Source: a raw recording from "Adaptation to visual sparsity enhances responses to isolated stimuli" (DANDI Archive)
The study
The authors image genetically targeted neurons of the motion-vision pathways in the optic lobe of living, head-fixed Drosophila by two-photon microscopy while the fly views light and dark patterns. They ask how these neurons adapt to stimulus sparsity, that is, whether contrast changes are rare and isolated or dense.

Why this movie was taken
It is one of many recordings across cell types and flies, not chosen for what it shows. Mi1 neurons (ON-pathway medulla cells) of a 2-7-day-old female (+;+;R19F01_UASGC7b) express jGCaMP7b, brighter with more calcium. Neighbouring optic-lobe columns serve neighbouring points of the visual field. Top: fluorescence, fixed contrast. Bottom: difference from each pixel's clip median (grey none, white brighter, black dimmer). One plane; 59.69 s from 12.5 min into a 15 min recording; 195 frames, each averaging 4 raw frames, about 0.31 s apart at the stated 13 frames/s (the file also gives 3). Which stimuli were shown, and when, is not recorded; scale unknown; the view may be rotated or mirrored. Images are background-subtracted and smoothed. Speckle is photon noise; paired black and white edges may be tissue motion; faint stripes may be stray stimulus light. Fast events are blurred.

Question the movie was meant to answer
Does Mi1 calcium change during visual stimulation, and if so where, when and in which direction?

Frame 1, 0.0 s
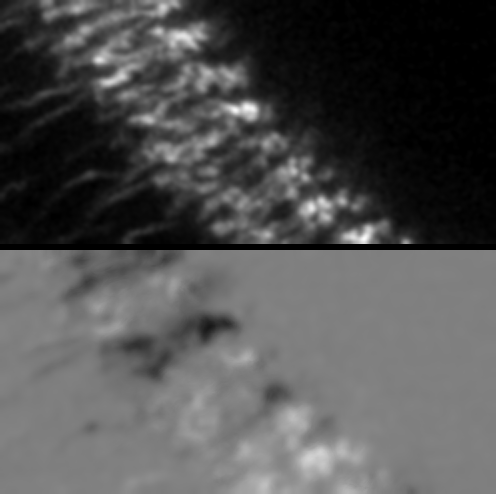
Mi1 neurons are columnar ON-pathway cells of the medulla, about one per column, so the population maps visual space point by point. Other work shows how they are driven: light hyperpolarises the lamina neuron L1, the main glutamatergic input to Mi1, and removing its inhibition lets Mi1 depolarise and gain calcium. That synapse is not the whole story: ON responses vanish when the glutamate-gated channel GluClα is lost everywhere but survive its loss in Mi1 alone, and GABA receptors also contribute (PMC6845231). Mi1 in turn feeds T4, the ON motion detector. Here jGCaMP7b reports Mi1 calcium, and the experiment asks how it follows contrast changes that are sparse or dense.

The bright diagonal band is a layer of Mi1 arbors, with knotted branches packed side by side. The thin, dim processes leaving one face are probably axons or cell-body fibres running to other layers; which medulla layer this is cannot be settled from the frame.

Calcium is already uneven across columns. One group of arbors lies about 20% below its clip median, in patches at both faces of the band that roughly line up along the column axis, as expected if one or two columns are low through their depth. Arbors further along the band are about as far above their median, and a small low spot borders them. These patches are broad and mostly lack paired light-dark edges, so local activity explains them better than tissue movement. Whether they reflect a stimulus is unknown, and the median is not a resting baseline.

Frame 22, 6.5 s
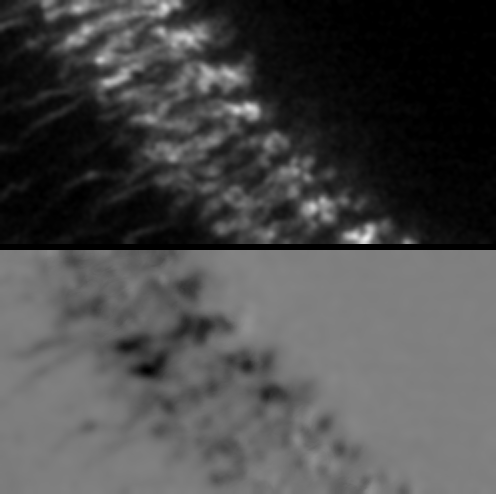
The group of neighbouring Mi1 columns that began above its median holds that raised calcium for more than 4 s, strongest at about 2.2 to 2.8 s, then falls close to its median between 4.3 and 5.5 s. Because the rise is confined to adjoining columns, it fits a local input from one part of the visual field. In other work Mi1 calcium peaks at a 5 s light step and settles to a plateau within 2 s (PMC6845231), so lasting or repeated light could hold it up. The fall would follow if light dimmed there and inhibition downstream of L1 returned, with sensor decay slowing the apparent drop. No stimulus record tests this.

The low arbors further along the band stay low apart from a brief weakening near 2.8 s, so their deficit is not a single short dip. From about 4 s the rest of the layer sinks too, and by 6.5 s nearly all of it, thin processes included, averages about 19% below its median. This is more than sideways movement accounts for, so it is probably a shared loss of calcium, although a focus change could contribute.

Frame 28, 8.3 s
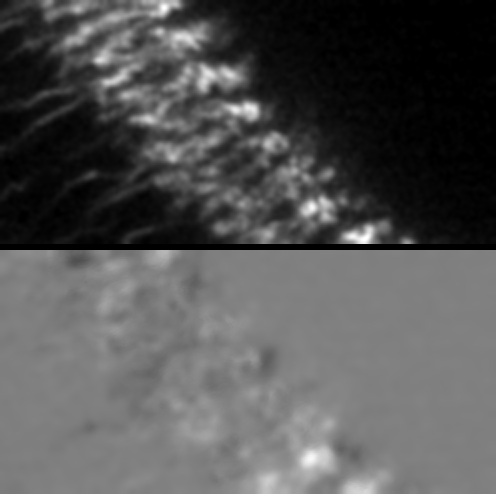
Mi1 calcium now changes in two ways, one local and one shared. Near one end of the imaged layer, a small group of arbors rises from about 7.1 to 7.4 s and stays raised, with adjoining arbors joining it by 8.3 s. Starting while the rest of the layer is low, this fits renewed ON drive to a few columns, probably from local brightening, though spread to neighbours does not show a moving stimulus.

The long-low columns stay well below median through 8.0 s. The deepest patch on one face eases by 7.7 s as a neighbouring arbor dips, so the columns are not locked together. Then, within one 0.3 s step, nearly all the low arbors return to about their median and much of the layer edges above it. A wide-field brightening that releases many Mi1 cells from L1's glutamatergic inhibition could do this. The thin processes recover too, which fits calcium entry throughout the cells, but a small focus shift could contribute.

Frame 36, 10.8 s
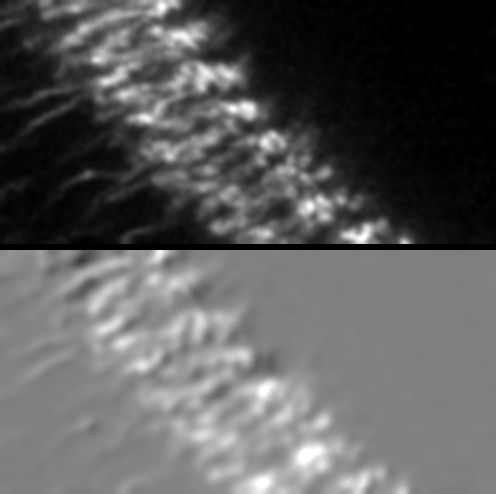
Two separate groups of Mi1 columns carry raised calcium for most of this interval, so drive is still uneven across the retinotopic map. The group near one end of the layer, up since about 7.4 s, stays above its median throughout. A second group, toward the opposite end and mainly at the face where the thin processes leave, is up by 8.6 s, highest at 9.5 s and weaker by 9.8 s. Its shorter rise fits a brief local ON input, while the longer one suggests repeated or lasting drive. Quick changes shared by the layer ride on both: it dips at 8.9 and 9.2 s, most clearly in the columns between the groups, and gains about 10% at 9.5 s.

Between 10.5 and 10.8 s almost the whole layer brightens by about 17%, thin processes included. The arbors also shift sideways, which adds paired light-dark edges, but the rise remains when that shift is allowed for and the arbors do not become sharper. It is also strongest in columns that cross the layer from face to face. A shared calcium rise is therefore the better reading, probably from wide-field brightening that releases many Mi1 cells from inhibition together, although some focus change cannot be excluded.

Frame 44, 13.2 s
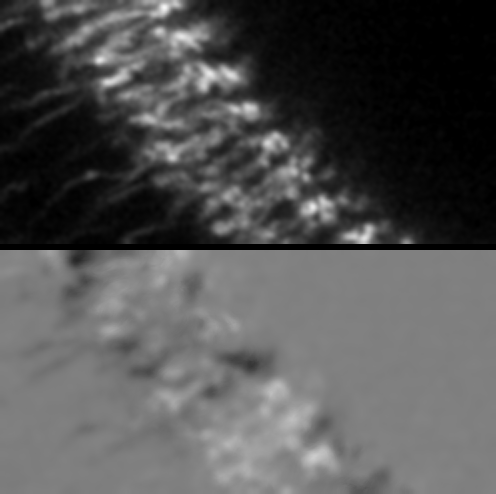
The shared rise in Mi1 calcium proves brief, and drive then becomes local again. At 11.1 s the layer is still about 17% above its median. It fades toward median by 11.7 s, as expected if a brief wide-field ON response ended and the sensor's decay drew out the fall.

At 12.0 s many adjoining columns in one half of the layer rise again through much of its depth, while much of the other half stays near or slightly below median. Local brightening could relieve inhibition of Mi1 there. The rounded arbor at the face opposite the thin processes is the highest, about 50% above its median.

The columns then diverge at that face. One arbor, high until 12.3 s, falls to about median by 12.6 to 12.9 s and well below by 13.2 s. Its neighbour on one side rises briefly at 12.9 s, while the rounded one on the other stays high until 13.2 s. The earlier offsets fit separate retinotopic inputs. The last step is partly shared, because the whole layer loses about 10% at 13.2 s, with these two arbors losing more.

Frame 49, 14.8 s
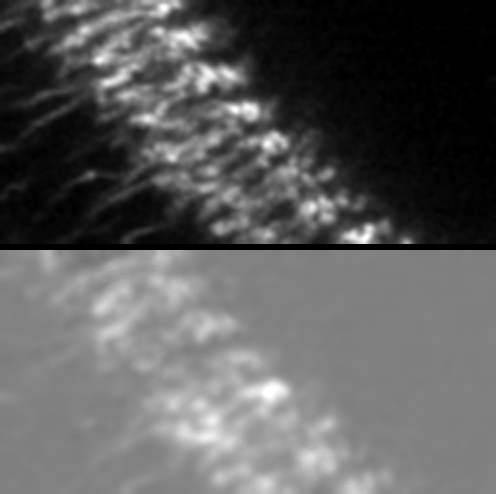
Mi1 drive stays local at first, then nearly the whole layer gains calcium within one 0.3 s step. The low arbor at the face opposite the thin processes recovers to about median by 13.8 s, while its neighbour rises from 13.5 to 13.8 s and fades by 14.5 s, again fitting separate retinotopic inputs. The layer briefly gains a little at 13.8 s. The long-raised half then sinks toward median by 14.5 s, as expected if its ON drive ended, and the recovered arbor dips again with one at the opposite face, possibly the same column.

At 14.8 s the layer rises by about 22% of its median. Both low spots are lifted above median, and the thin processes rise by a similar fraction. Paired light-dark edges are almost absent. The rise is also organised by column: the rounded arbor and a group at the opposite face, which line up along the column axis, gain about 40% or more, two to three times as much as many columns elsewhere. That pattern is hard to get from refocusing or from unequal sensor levels, so a shared calcium rise with extra drive to a few columns is likely, probably from wide-field brightening that was stronger, or more effective, at their points of the visual field.

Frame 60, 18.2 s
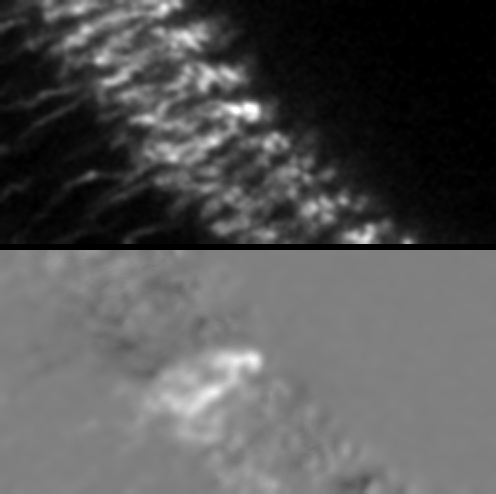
Mi1 drive settles onto a group of adjoining columns and then narrows. The shared rise is uneven by 15.4 s: columns midway along the layer stay highest or climb further at both faces, while those toward one end start to fade. That end brightens again by 16.9 s, when the layer as a whole is about 25% above median, then falls to about or slightly below median by 18.2 s, suggesting a second brief, wider ON input.

The middle columns stay raised throughout, dipping somewhat at 16.0 to 16.3 s. Such persistence fits repeated or lasting local light, with slow sensor decay bridging short gaps. Their border with the fading end stays in place, while on the other side calcium drains from 16.9 s, most clearly in the arbor that was brightest at 14.8 s, which is already near median at 17.8 s.

The last step is different. Between 17.8 and 18.2 s the whole layer, the strip included, loses about 10% together, so the strip looks narrower than the local change alone would make it. What remains crosses the layer from face to face, as expected for calcium raised along individual columnar cells, and movement explains it poorly. Drive probably ended at some neighbouring points of the visual field, but this does not establish a moving stimulus.

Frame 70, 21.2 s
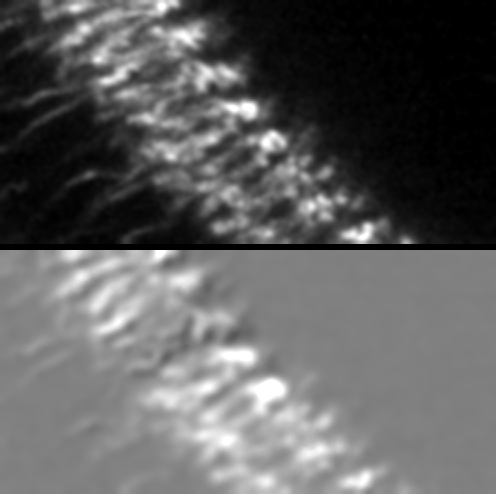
Mi1 calcium passes from one narrow raised strip to a narrow low strip beside it, and then rises across most of the layer. At 18.5 s nearly all columns brighten by about 12% of their median while the old strip is still high, so part of its earlier isolation was momentary. By 19.1 s that wider rise is fading, and the strip sinks to near its median by 19.7 s, as expected if its ON drive ended.

The columns bordering it fall below median from 19.1 s and are about 10 to 25% low at 20.6 s, in a band crossing the layer from face to face. Local dimming could do this by depolarising L1 and restoring inhibition of Mi1. The arbors jitter at 20.3 s, but the low band is there before and after, so movement alone explains it poorly.

By 21.2 s most columns are well above median, most strongly in the rounded arbor at the face opposite the thin processes and in columns in line with it at the other face. The low band recovers only to about or slightly above median, so a wide ON input probably adds to uneven local states. Fine stripes toward one end suggest movement contributes there.

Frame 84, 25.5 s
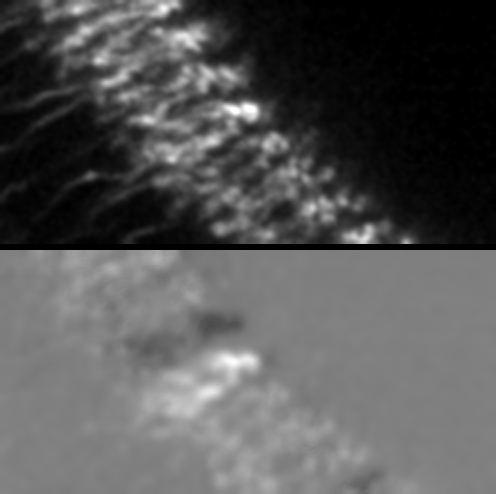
Mi1 drive outlasts the wide rise in only a few columns, and the low band beside them returns. The layer stays broadly above its median to 23.4 s, apart from a dip of about 9% shared by most of it at 22.2 s, with the strongest calcium in the middle columns. The brightest arbor, at the face opposite the thin processes, then falls to half its height by 24.0 s, while its neighbour keeps nearly the same calcium to 25.2 s. Such a split fits ON drive ending at one point of the visual field and continuing at the next, with sensor decay slowing the visible fall.

On one side of the strip the nearest columns sink close to median by 24.9 s. Columns on the other side weaken by 24.0 s, recover fully at 24.6 to 24.9 s and fade again, a second local ON input of their own; the changes are too large and too local for the small arbor shifts at those times.

At 25.5 s most of the layer loses about 9% in one step, which makes the contrast starker. A strip crossing the layer remains raised, directly beside columns below median at both faces, apparently the low band seen before 21.2 s. Opposite local inputs, probably a light-dark border, explain this better than movement. The earlier wide rise therefore masked the low band only temporarily.

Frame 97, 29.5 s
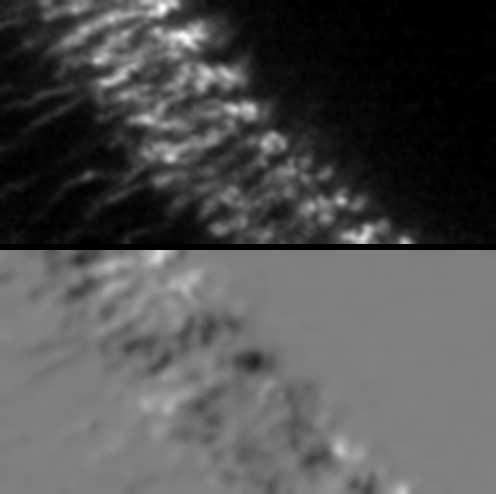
Mi1 drive peaks across most of the layer, then drains away until the long-raised strip loses its calcium too. At 26.2 s most columns are up and the low band is lifted to about median or just above, again as expected if a wide ON input adds to local states. This rise is brief: the rounded arbor beside the strip is highest at 26.2 to 26.5 s, weaker by 26.8 s, near median by 27.1 s and about 17% below it by 27.7 s, when much of its half of the layer is also below median and the low band has returned.

The strip fades more slowly, still raised at 27.7 s and mostly near median by 28.9 s. Its brightest arbor, at the face opposite the thin processes, then falls well below median by 29.5 s. Going below median suggests local dimming, with inhibition downstream of L1 restored, rather than only an ended ON response. Striped paired edges at 28.3 and 29.5 s show movement, but the low band and falling arbor are also present at 28.9 s, when these are weaker.

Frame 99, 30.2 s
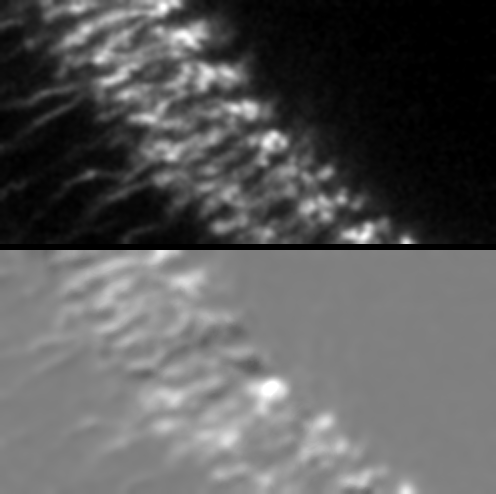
Mi1 drive returns locally and then spreads, and neighbouring columns end up in opposite states. At 29.8 s, the rounded arbor at the face opposite the thin processes rises, as does a patch at the other face, while the deeply low arbor beside it recovers only slightly. Local brightening that relieves L1's glutamatergic inhibition in some columns but not the next would explain this. The rounded arbor's rise is unlikely to be movement, because it starts when paired edges are weak.

By 30.2 s the rounded arbor is far above its median, and most of the layer has risen, including columns that were low at 29.5 s toward one end. The thin processes brighten slightly too. Another wide ON input probably adds to the local drive, as at 21.2 and 26.2 s. The low arbor is only partly lifted, again fitting a summed local deficit. Striped paired edges in the other half of the layer mean movement or refocusing probably contributes to the rise there.

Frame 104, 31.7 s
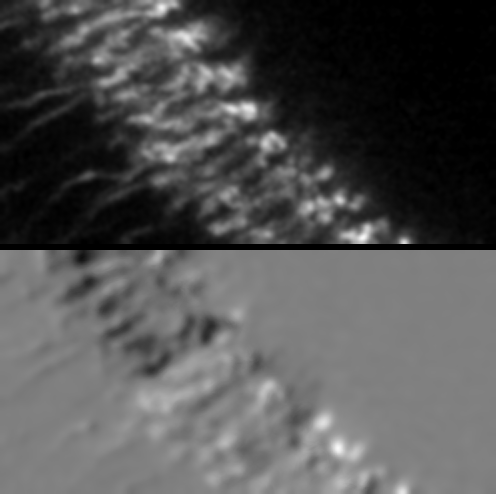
Mi1 calcium peaks across much of the layer, then separates into a raised group of columns bordered by a falling one. At 30.5 s the shared rise continues with far fewer striped edges than at 30.2 s, so much of it is probably calcium. It is strongest in the rounded arbor and in columns reaching the face where the thin processes leave, and the low arbor beside the rounded one is lifted to about median or above.

One half of the layer fades by 30.8 s while the rounded arbor stays high. That arbor drops sharply at 31.1 s; movement may exaggerate this step, because paired edges return. The fading half then sinks below median, progressively to 31.7 s, and ends at a border crossing the layer beside still-raised columns. Local dimming, with L1's glutamate again inhibiting Mi1, would explain that sustained fall, next to points still receiving or only just losing ON drive. Arbors toward the other end stay raised at the opposite face, although movement sharpens their spots.

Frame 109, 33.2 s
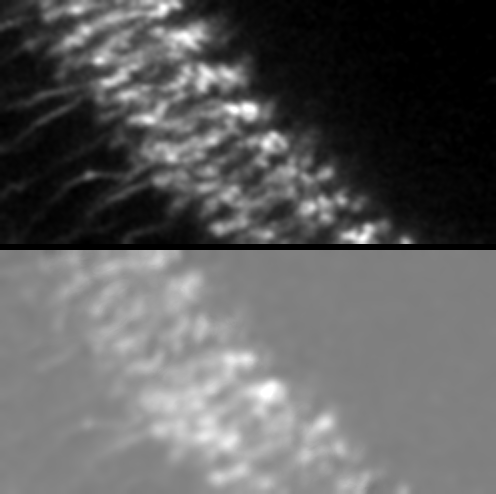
Mi1 calcium recovers column by column, then rises across nearly the whole layer over two 0.3 s steps. The low half shrinks from its far end. Arbors there are mostly back near or above median by 32.9 s, leaving low patches at both faces that line up along the column axis. This fits local dimming that ends at some points of the visual field but persists at others, where Mi1 is still inhibited. Movement exaggerates the contrasts at 32.3 s, but the low patches are also clear at 32.0 and 32.9 s, when paired edges are few. The bordering strip stays raised, while columns beyond it dip at 32.0 s and recover by 32.9 s.

The layer gains about 7% at 32.9 s and a further 14% at 33.2 s, when the thin processes brighten too and paired edges are few. The last step is strongest in a strip of columns crossing the layer from face to face, which ends in the rounded arbor, while the formerly low columns end only modestly above median. Such a columnar pattern favours calcium over refocusing. It probably reflects wide-field brightening, again as if wide and local inputs add.

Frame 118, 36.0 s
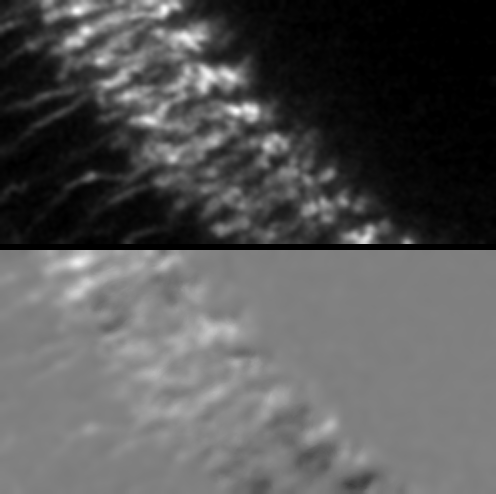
Mi1 calcium peaks at 33.5 s, about 26% above median across the layer, and then drains unevenly while formerly low columns hold their gain. The strip next to the middle columns, still low at both faces at 32.9 s, is now about 15 to 19% up and stays near there to 35.7 s. The shared rise weakens by 33.8 s and strengthens again at 34.2 s, which fits a second wide or overlapping ON input; few paired edges accompany this rebound, so movement explains it poorly.

The rounded arbor fades from 34.5 s, while the arbor of the newly raised strip on the same face stays high to 35.7 s. Holding a level for two seconds is more than sensor decay would give, so local light there was probably repeated or lasting. ON drive therefore seems to end at different times at separate retinotopic points.

Beyond the rounded arbor, columns that dipped slightly at 33.8 s sink again from about 35.4 s at the thin-process face and are well below median in several places at 36.0 s. Local dimming that restores inhibition of Mi1 is a probable cause. The last step also includes a fall of about 8% shared by the whole layer, which deepens these low spots.

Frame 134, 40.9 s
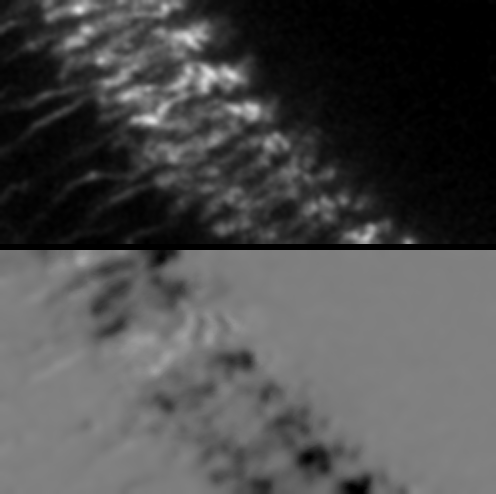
Mi1 calcium falls across the whole layer, rises once more, then drains until low columns flank a strip that keeps its calcium longest. At 36.3 s every column loses about 14% of its median in one 0.3 s step, whatever its earlier state, and at 36.9 s nearly all regain about 17%. Brief wide-field dimming and brightening would do this, but changes so even could also include a focus change. At 36.9 s most arbors are above median, the rounded arbor most strongly; one arbor beyond it stays low. By 37.5 s this rise is gone.

Columns beyond the rounded arbor remain well below median nearly throughout, so their deficit is lasting. At 39.4 s a strip crossing the layer is raised, between these columns and others sinking toward the opposite end. There, arbors at the face away from the thin processes and within the layer are well below median by 40.0 s, while the strip fades only to slightly above it. At 40.9 s the layer drops by a further 9%, and columns on the strip's other side, including the rounded arbor, are low too. Local dimming that restores inhibition of Mi1 at different times would explain this staggered loss. Movement affects 38.5 s, and fine ripples the strip at 40.9 s, but the main low patches recur in the same arbors.

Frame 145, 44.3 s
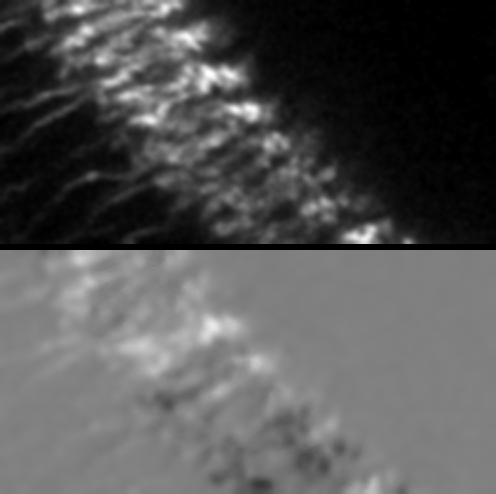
Mi1 columns hold opposite relative states for about 3 s while the layer as a whole swings quickly up and down, and calcium then rises across much of it. At 41.2 s nearly the whole layer is low, about 23% below median, and even the strip crossing it from face to face is near or slightly below median. From 41.5 s the strip is mostly at or above median again beside low arbors, and it builds by 43.1 s to about 10 to 15% up while its neighbours stay low. Continued or repeated local light could drive the strip, with Mi1 still inhibited at darker neighbouring points.

At 42.2 s every column gains about 12%, and by 42.5 s most of this is lost. Sideways movement is large at that moment but does not account for it, because the change is even and the thin processes share it; brief wide-field light or a focus change could.

By 44.3 s the low columns toward one end are at or above median, and the rounded arbor is back at median. The thin processes brighten slightly and paired edges are few, so calcium probably rose, perhaps through wide-field brightening. Columns beyond the rounded arbor are only partly lifted and a low patch persists at the thin-process face, again as if wide and local inputs sum.

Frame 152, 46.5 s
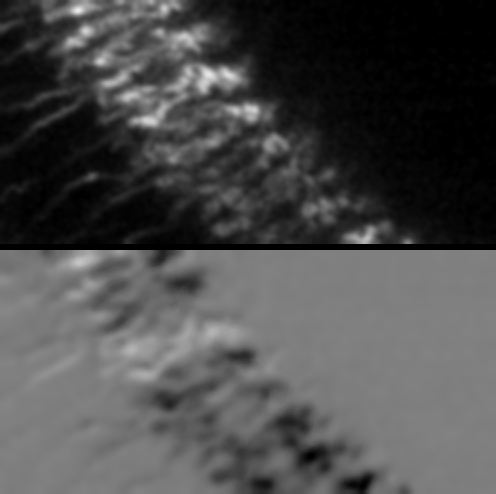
Mi1 calcium peaks in one more shared rise and then drains on both sides of a strip that keeps its drive. At 44.6 s most columns are above median and the low patches are partly lifted, but by 44.9 s the rise is fading, as expected after a brief wide ON input.

From 45.5 s the columns flanking the strip sink below median. The arbor at the far end, raised at 44.6 s, is very low by 46.2 s, and arbors at the opposite end fall at the face away from the thin processes. Local dimming that restores L1's glutamatergic inhibition is the probable cause, while continued or repeated light could sustain the strip, which still crosses the layer from face to face. Even the strip weakens by 46.5 s.

Striped edges at 45.5 and 46.5 s mean movement sharpens some contrasts, but the raised strip and main low patches are also present at 45.8 and 46.2 s, when stripes are weaker. This repeats the 40.9–43.7 s pattern, so the wide rise again only briefly masked the local states.

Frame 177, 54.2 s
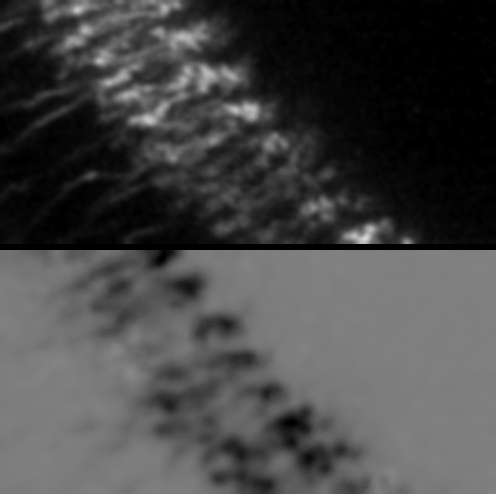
Mi1 calcium stays low across most of the layer, with three deeper shared losses and a local state that persists beneath them. The strip keeps more calcium than its neighbours, but it is not spared: it slips to or below its median between 46.8 and 48.0 s, recovers modestly by 49.5 s and is low again at 50.8 to 51.1 s. In that second loss every column drops by about 14% in one 0.3 s step, and by 51.4 s most have regained it. The far-end arbor, very low at 46.5 s, is slightly above median at 48.6 to 48.9 s while its neighbours stay low, so it probably receives its own local light input.

By 51.7 s the half toward the opposite end is at or modestly above median, as is an arbor on the strip's other side. This modest ON input never lifts the lowest columns near the far end above median.

By 52.9 s both halves are sinking, and at 53.2 s the layer reaches its lowest, about 28% below median, with the thin processes equally dim. It half recovers at 53.8 s and falls again at 54.2 s. Broad dimming that restores inhibition of Mi1 could cause such dips. They are so even, and reverse so fast, that brief focus changes remain possible, although sideways movement does not explain them.

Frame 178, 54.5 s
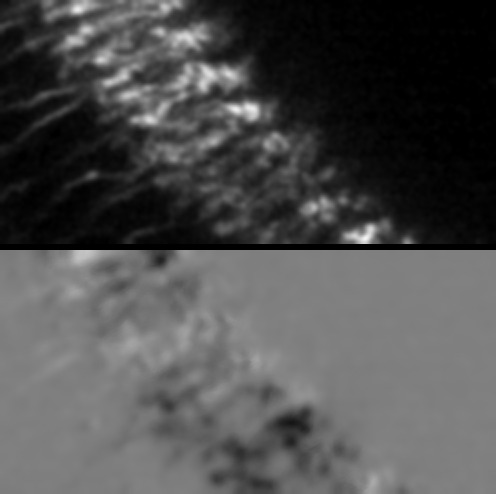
Mi1 calcium recovers across the whole layer within one 0.3 s step, so the broad loss at 54.2 s was short-lived. Nearly every column gains about 10 to 20% of its median, including those that stay low. Several arbors at the face opposite the thin processes, well below median a moment ago, are back near it, and the middle columns edge slightly above. The thin processes brighten too. A wide-field brightening that relieves inhibition of many Mi1 cells would explain so fast a shared rise. The gain is unusually even, and the arbors neither sharpen nor shift enough to account for it; a small focus change cannot be ruled out.

A group of columns toward the far end still ends well below median, although the arbor beyond it rises slightly above. At the opposite end, one arbor remains low while another, at the thin-process face, is raised. The relative order of the columns is therefore kept, which fits a wide ON input adding to local deficits, with Mi1 probably still inhibited at darker points of the visual field.

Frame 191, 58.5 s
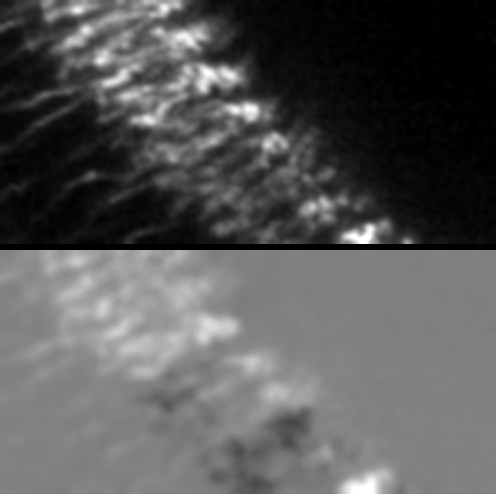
Mi1 drive stays weak for about 3 s, with quick changes shared by all columns, and then calcium rises together across the layer. The layer falls by about 14% in one 0.3 s step at 56.0 s, regains about 19% at 56.3 s, and falls again at 56.6 and 57.5 s with a partial rebound at 57.2 s. The thin processes follow each change. Sideways movement does not explain these swings; brief wide-field light and dark inputs could, but falls this fast and even may include focus changes. The rebound at 56.3 s is more columnar: it is largest in the rounded arbor and its neighbours, which briefly reach or approach median.

Columns toward the far end are otherwise well below median, with low patches at both faces, so their deficit outlasts the swings and probably reflects sustained dimming. The far-end arbor departs first. It is clearly raised at 57.8 s, while most others are at or below median, and by 58.5 s it is the strongest. Local light at its own point of the visual field, later joined by a wider ON input, would explain that order.

From 57.8 to 58.2 s all columns gain about 16%, and by 58.5 s about half of the layer or slightly more stands above its median. The low columns rise by a similar fraction but start lower, so many remain below median, again fitting summed wide and local inputs.

